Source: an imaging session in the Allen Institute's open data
# Eye position reshapes the picture preferences of somatostatin cells in visual cortex

An inhibitory neuron in this mouse's visual cortex lets the same photograph flash past more than twenty times with barely a response. Then the eye jumps sideways, and the cell answers every flash. The eye jumps back, and the cell falls quiet. Nothing on the screen has changed.

The neuron is one of eight somatostatin (Sst) cells recorded together. Such cells are often described as averaging the activity of a wide stretch of cortex. Most of these eight were particular about where the eye was pointing: knowing its position as well as the picture made their flash responses, on average, twice as predictable. They also disagreed about change. A switch of picture strengthened the responses of two cells and weakened those of four, whereas an eye movement strengthened all eight.

## The circuit and the experiment

Other work has established that Sst cells gather excitation from surrounding pyramidal neurons and return inhibition mainly to their dendrites. They are in turn inhibited by a second class of interneuron, the VIP cells. Their wide pooling has been proposed to explain why large stimuli suppress pyramidal cells (Adesnik et al., 2012, Nature). Where and when Sst cells fire therefore helps decide which inputs a pyramidal cell can act on.

The eight cells, called A to H here, lay 275 micrometres deep in primary visual cortex, at about the level of lower layer 2/3, in a male mouse aged 171 days. Their calcium signals were imaged 31 times a second. Activity is given as ΔF/F, the rise above a cell's resting brightness once the surrounding background is removed. That background was large, so the percentages run high, especially in the dim cells A, C and G. It included stray light from the screen, which confirmed that stimulus and recording were aligned to within one frame. Resting brightness was tracked through the session because the focus appeared to drift, dimming cell B by about 70%.

The mouse was head-fixed and free to run on a disc. For an hour, one of eight natural pictures flashed for a quarter of a second every three quarters of a second. Licking when the picture changed earned water. The mouse had been trained on other pictures and had met this set in three earlier sessions. Five minutes of grey screen came before and after the task, followed by ten showings of a 30-second film.

The mouse performed poorly. It often licked too early, and it licked in time for 21 of 233 scored changes (9%), no better than for sham changes in which the picture stayed the same (5 of 33). It ran in stop-and-go bursts and moved about 80% of the time. These are therefore the cells of an active animal that was collecting few rewards.

## 1. Eye position rewrites the cells' picture preferences

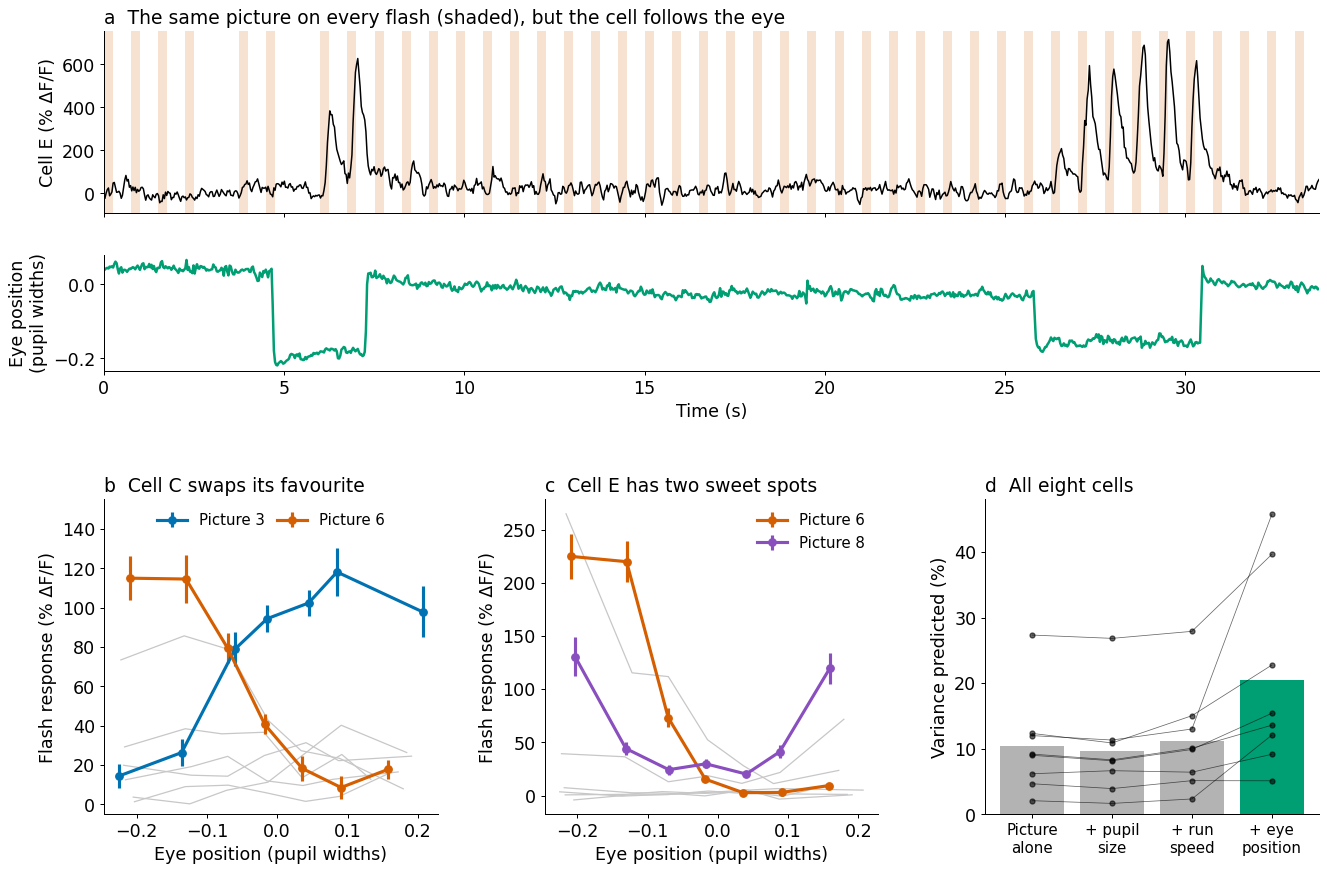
*A clear example of a cell following the eye (a), responses to each picture at different eye positions (b, c; the other pictures are grey), and the share of flash-to-flash variation predicted in held-out data (d; each line is a cell). Error bars are standard errors.*

The eye made about 820 saccades, or rapid jumps, during the task, typically 2.7 seconds apart. A typical jump moved the pupil by a fifth of its own width. That was enough to transform a response. Cell E answered one picture with 225% ΔF/F at one end of the eye's range and only 3% a little past the middle. It answered another picture strongly at both ends of the range and weakly in between.

Cell C swapped favourites. Toward one side it gave 115% to one picture and 14% to another. Toward the other side it gave 18% and 98%. The swap appeared in both halves of the session, and during both fast and slow movement.

Across the eight cells, picture identity predicted 10% of the variation in responses to repeated flashes, and eye position alone only 1%. The two together predicted 20%. Cell E gained most, from 12% to 46%, while the other seven went from about 9% to 16%. Adding running speed to the picture raised the average only to 11%, as did brain displacement or time in the session. Pupil size added nothing. Seven cells gained from eye position even with those rivals allowed for, and beyond anything achieved by pairing responses with eye positions from the wrong moments. Cell A did not. On average, the new response level was fully present on the first flash after a saccade and absent on the flash before it.

The population's whole pattern shifted. With the eye on one side, the activity of the eight cells identified the picture on 57 to 60% of flashes, where guessing would give 12.5%. The same readout applied with the eye on the other side managed only 24 to 25%.

The probable mechanism is simple: each cell is driven by a limited patch of the visual field, and a saccade slides a different part of the picture into that patch. A signal that just turned the cell up or down with eye position could not raise the response to one picture while lowering it for another. Such scaling predicted only 14% of the variation. The result agrees with evidence that Sst cells are sensitive to how well a stimulus is centred (Dipoppa et al., 2018, Neuron), although receptive fields were not mapped here. It suggests that the pattern of inhibition on local dendrites is redrawn every few seconds, even in front of an unchanging scene.

## 2. A change of picture splits the cells

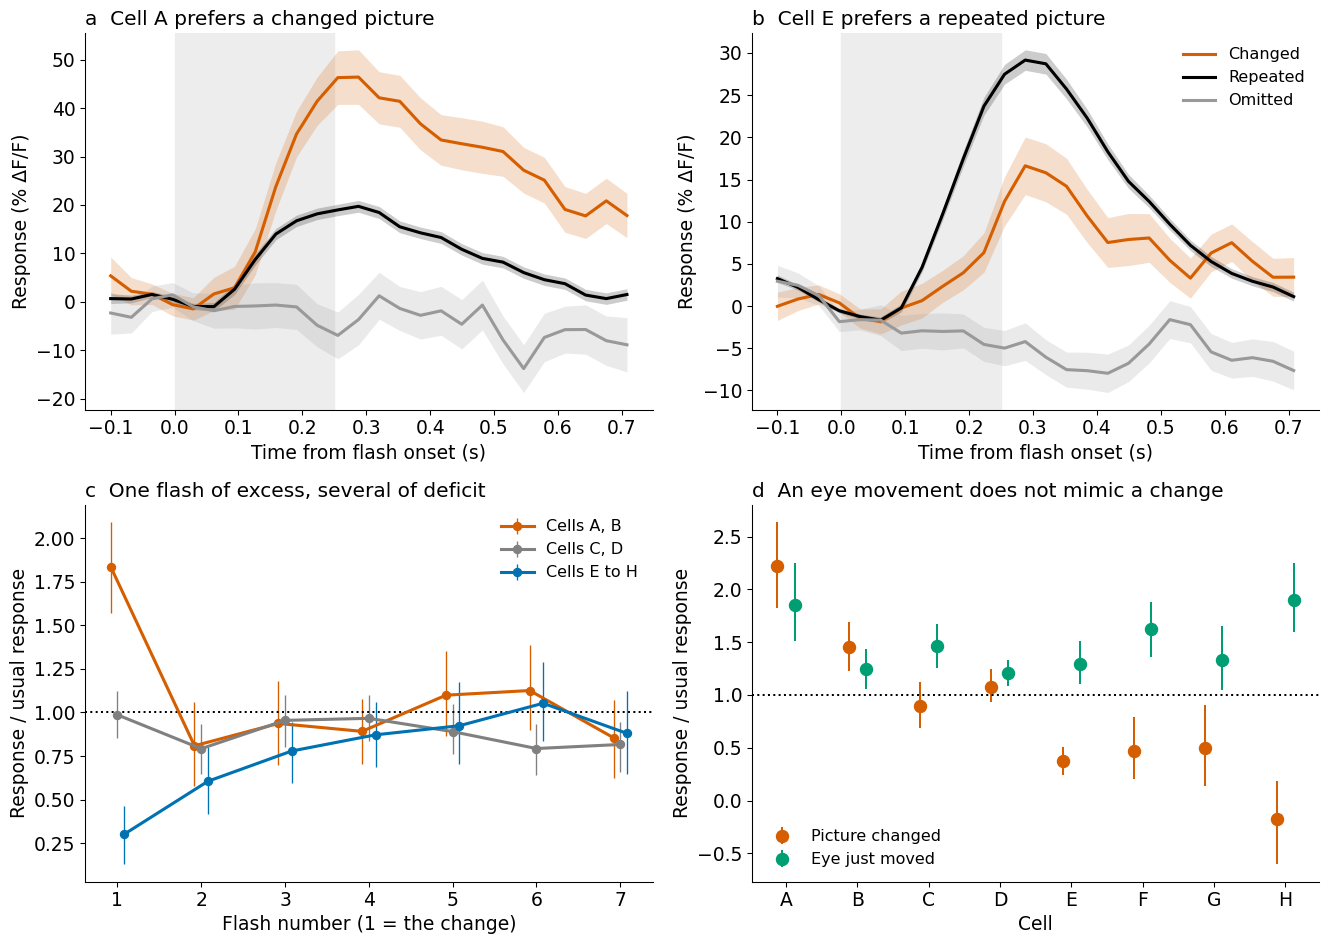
*Mean responses with standard errors (a, b). Below, responses are divided by the cell's usual response to a repeat of the same picture at the same eye position, with 95% intervals (c, d).*

Averaged together, the cells seemed nearly indifferent to a change, giving 0.85 times their usual response. That average concealed opposite behaviours. Over 237 changes, cells A and B gave 2.2 and 1.5 times their usual response. Cells C and D were unaffected. Cells E to H together gave only 0.30 times their usual response (95% interval 0.13 to 0.46), or about 0.5 if less background is removed. The strengthened and weakened cells kept their directions in both halves of the session.

The two effects seemed to run on different clocks. The excess in A and B was gone by the next flash. The deficit in E to H faded over a second or two, from 0.30 on the change to 0.61, 0.78, 0.87 and 0.92 on the next four flashes.

The split survived comparison with repeats matched for picture, gaze, speed and brain motion, and it appeared on changes with no licking. The course of recovery is less firm. Cells E to H were already at about 0.75 on the flash before a change, so the later steps may not be a deficit at all. In the 84 cases where the eye held still from the change through the fifth flash, their response doubled over that span, but not significantly (p = 0.09 to 0.3, depending on the test). Cell H was also sensitive to brain movement, so its apparent total loss is probably exaggerated. The other three gave 0.37 to 0.49.

Sst cells that weaken and Sst cells that strengthen during sustained stimulation are known to coexist (Heintz et al., 2022, Nature Communications). In layer 4, Sst cells prefer gratings made familiar over days (Hayden et al., 2021, Journal of Neuroscience). Here a preference for the repeated picture was rebuilt within seconds. A reasonable guess is that A and B inherit the burst of pyramidal cells responding to a fresh picture, while E to H are held down by VIP cells or need repeated input to build up. Their targets would be briefly released from inhibition just when something new appears.

## 3. An eye movement does not count as a change

A saccade also gives a cell new input. If cells E to H were simply slow to respond to anything new on their patch of retina, a saccade should weaken them as a change does.

It did the opposite. For 380 flashes arriving within half a second of a large saccade, these four cells gave 1.5 times the response expected for that picture and the new eye position. All eight cells were enhanced, by 1.2 to 1.9 times, with G the least certain. Saccades in either direction worked, and allowing for running and brain motion only trimmed the average from 1.48 to 1.41. By the next flash the enhancement had mostly faded, to between 1.1 and 1.2.

A saccade alone did little to most of the cells. On the grey screen it was followed by a small rise in A and B, but by no consistent rise in the other six. Nor was there a rise in the 17 cases where the flash following a saccade was omitted. In most cells, the eye movement seems to increase the response to whatever is shown next.

Mouse visual cortex receives a non-visual saccade signal from the pulvinar nucleus of the thalamus (Miura and Scanziani, 2022, Nature), which could supply such a boost. A purely visual account is also possible. A shifted picture may recruit fresh, unadapted inputs while remaining similar enough overall to escape the suppression that a different picture causes. This session cannot separate the two, but it does show that half of these cells treat a moved eye and a changed world in opposite ways.

## 4. Some cells answer about 50 milliseconds before others

Every cell responded reliably to at least four of the eight pictures. Cells D, F and A were the quickest, reaching half of their peak about 110 milliseconds after flash onset. Cell B followed at 127 milliseconds, H at 141, and E, G and C at 160 to 168. The same four cells were the earliest in both halves of the session, though not in the same order. The signals peaked at 230 to 290 milliseconds, around the time the picture vanished.

The timing did not follow the split over change, since the weakened group included both an early cell and late ones. Nor was it fixed for a cell: G reached half height at 121 milliseconds for one picture and 176 for another, a gap as large as that between cells. That points to differences in how quickly each cell's inputs accumulate, although calcium handling must add delays of its own.

The rhythm alone did not drive the cells. On 195 occasions when a flash was omitted, none gave a detectable response, and activity simply decayed. VIP cells in this task ramp up during omissions of familiar pictures (Garrett et al., 2020, eLife). These Sst cells did not fill in the missing picture.

## 5. Running amplifies the picture responses of six cells

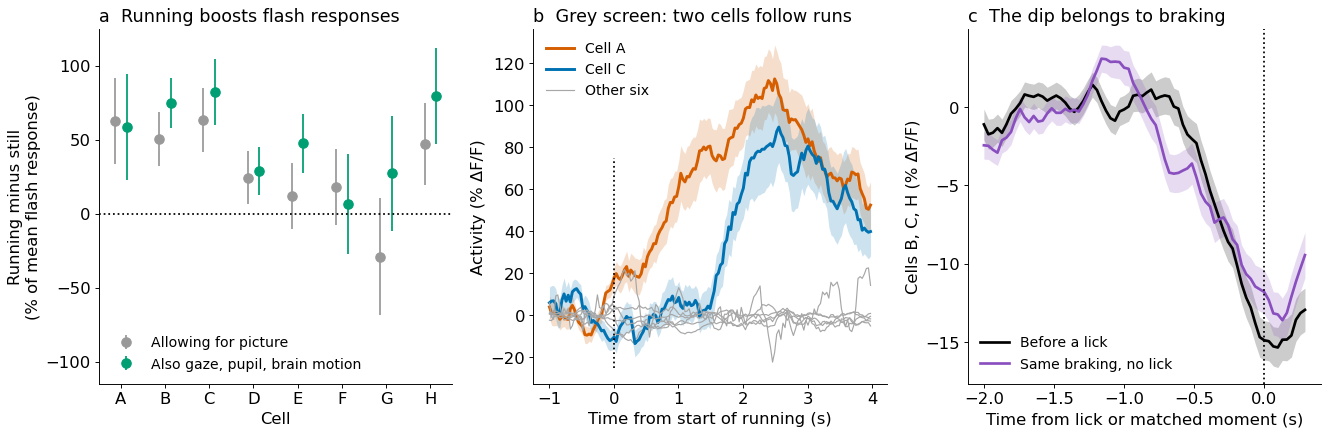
*The effect of running on each cell's flash response, with 95% intervals (a). Activity around 33 starts of running on the grey screen (b), and before licks or matched slowdowns (c), with standard errors.*

With picture, gaze, pupil size and brain motion allowed for, six cells responded more when the mouse ran faster than 15 centimetres per second than when it stood still. The increase was 29 to 82% of each cell's average response. Any effect in F and G was uncertain, and no cell was reliably suppressed.

Gaze could mask part of this effect, because the eye tended to jump one way as the mouse sped up and the other way as it stopped. Cell E looked nearly indifferent to running, with an increase of 12%. But stopping carried the eye toward that cell's best position. With gaze and the other factors allowed for, running added roughly 30 to 50%.

On the grey screen after the task, six cells stayed nearly silent through bursts of fast running. Cells A and C rose by about 110% and 90% ΔF/F. Cell A reached half height 0.9 seconds after the start, just behind the running itself at 0.75 seconds. Cell C took 1.8 seconds.

They were not simple speedometers. In the half of these runs with the eye furthest to one side, A and C rose by about 150% and 115%. In the other half they rose by only 40% and 25%. A grey screen is still something to see, and a view of its edge may have supplied the drive. Arousal may also matter. During the opening grey period, when the pupil was much narrower, the mouse ran almost without pause at an average of 35 centimetres per second, and cell C stayed quiet.

The enhancement agrees with reports that running increases Sst activity during visual stimulation, but not in darkness (Pakan et al., 2016, eLife; Dipoppa et al., 2018). Extra excitation probably outweighs any extra inhibition from VIP cells.

## 6. The cells reflect braking but do not announce a lick

The mouse slowed before licking, from 14 to 6 centimetres per second over the two seconds before 400 lick bouts. In the last 0.4 seconds, the signals of cells B, C and H fell by 7 to 14% ΔF/F. This looks like inhibition being lifted in preparation for action.

However, moments with the same braking and brain displacement but no lick produced almost the same dip, and none of the three cells distinguished the two. Some of the dip is probably lost running drive. Some, especially in B and H, is probably the tissue shifting out of focus.

Braking also showed that the mouse saw more than its licks suggested. On 153 missed changes that found it running, it cut its speed by more than half within a second in 56% of cases. It did so for only 25% of 28 sham changes (p = 0.004) and 22% of about 900 ordinary repeats. The split among the Sst cells appeared whether or not the mouse slowed, and no cell's response predicted how hard it braked. Their change signal looks like a sensory event, although correct licks were too few to rule out a link to choice.

## 7. A film drives the cells harder than the task pictures

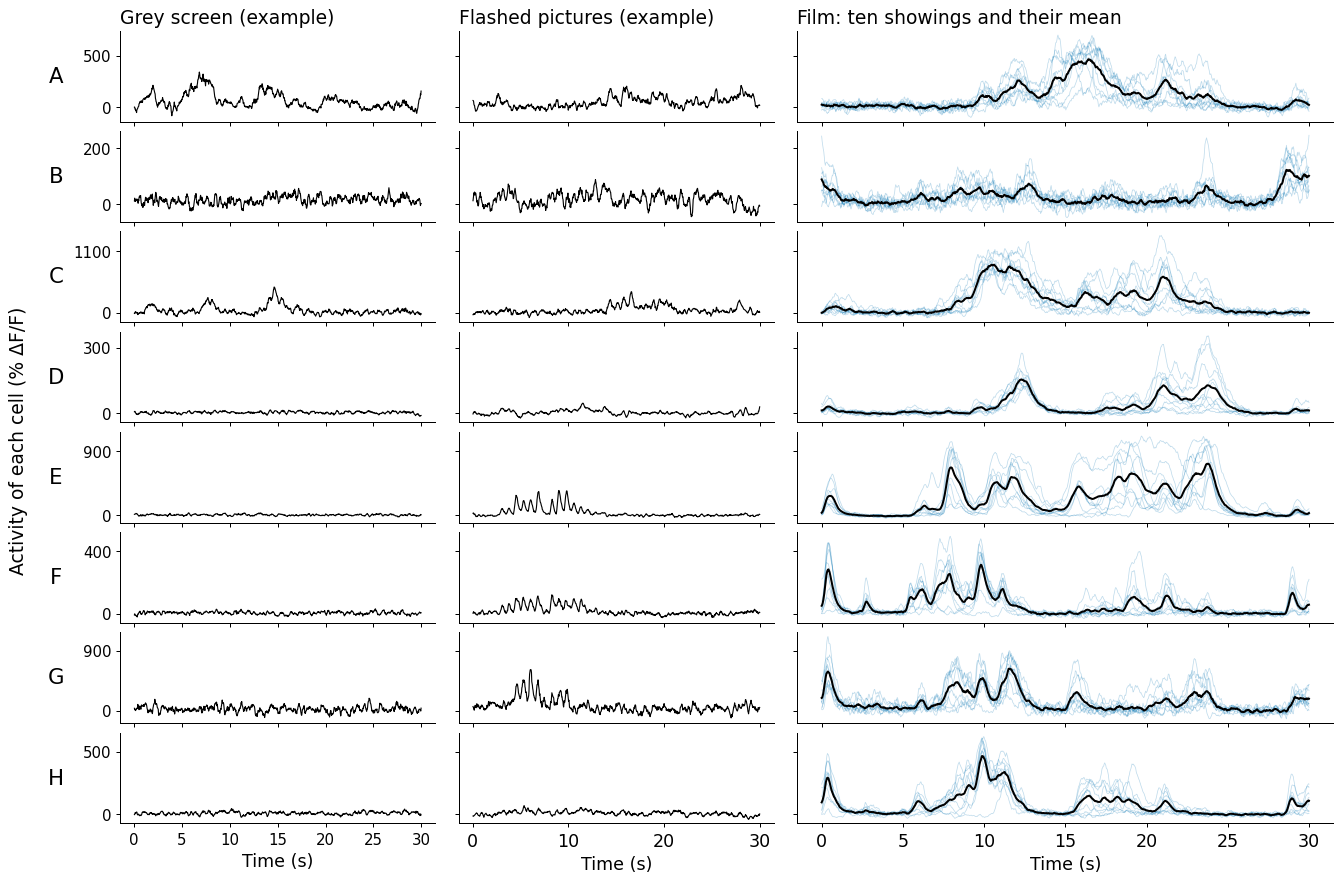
*Thirty-second samples from each condition, with one vertical scale for each cell. Blue lines are individual showings of the film.*

The task seldom drove these cells hard. During the film, peak activity, meaning the level exceeded 1% of the time, was 1.7 to 5.6 times that in the last ten minutes of the task, with a median of 3.3. Even a cell's largest response in the whole task was typically half its largest in the film. The advantage held whether the mouse was running or still. Arousal alone is an unlikely cause, since the pupil was nearly as wide on the preceding grey screen, when six cells were quiet.

Each cell favoured particular moments. It stayed above half of its peak for only 8 to 27% of the film, and returned to those passages on successive showings. Correlations between showings were 0.5 to 0.7, against at most about 0.3 with the timing scrambled. Some moments were shared: five cells peaked about 10 to 12 seconds in, and the time courses of F, G and H correlated by 0.6 to 0.7. Cell A instead peaked at 16 seconds, E at 24 and B at 29, and the average correlation between cells was only 0.30.

Part of the film's advantage probably comes from duration. Large rises over a flash-length interval were about 1.9 times those in the task, a smaller margin than for the peaks. Excitatory synapses onto Sst cells are known to strengthen during sustained firing, which would favour continuous moving scenes over brief stills. The calcium indicator also accumulates signal, so the ratios should not be read as firing rates.

## What this says about the circuit

In this patch of cortex, Sst cells behaved less like one pool than like several partly overlapping channels. Picture content and eye position together selected which cells responded. Running and a recent saccade increased the response. A change of picture briefly shifted activity from one set of cells to another while lowering the average only slightly.

These are eight cells in one mouse, and active cells are more likely to be detected than silent ones. The groups need not be molecular subtypes, and neither pyramidal nor VIP cells were recorded. The most useful open question is whether the cells that favour change and those that favour repetition inhibit different targets. If they do, a new scene could redirect dendritic inhibition within a single flash, with little trace in the average Sst signal.

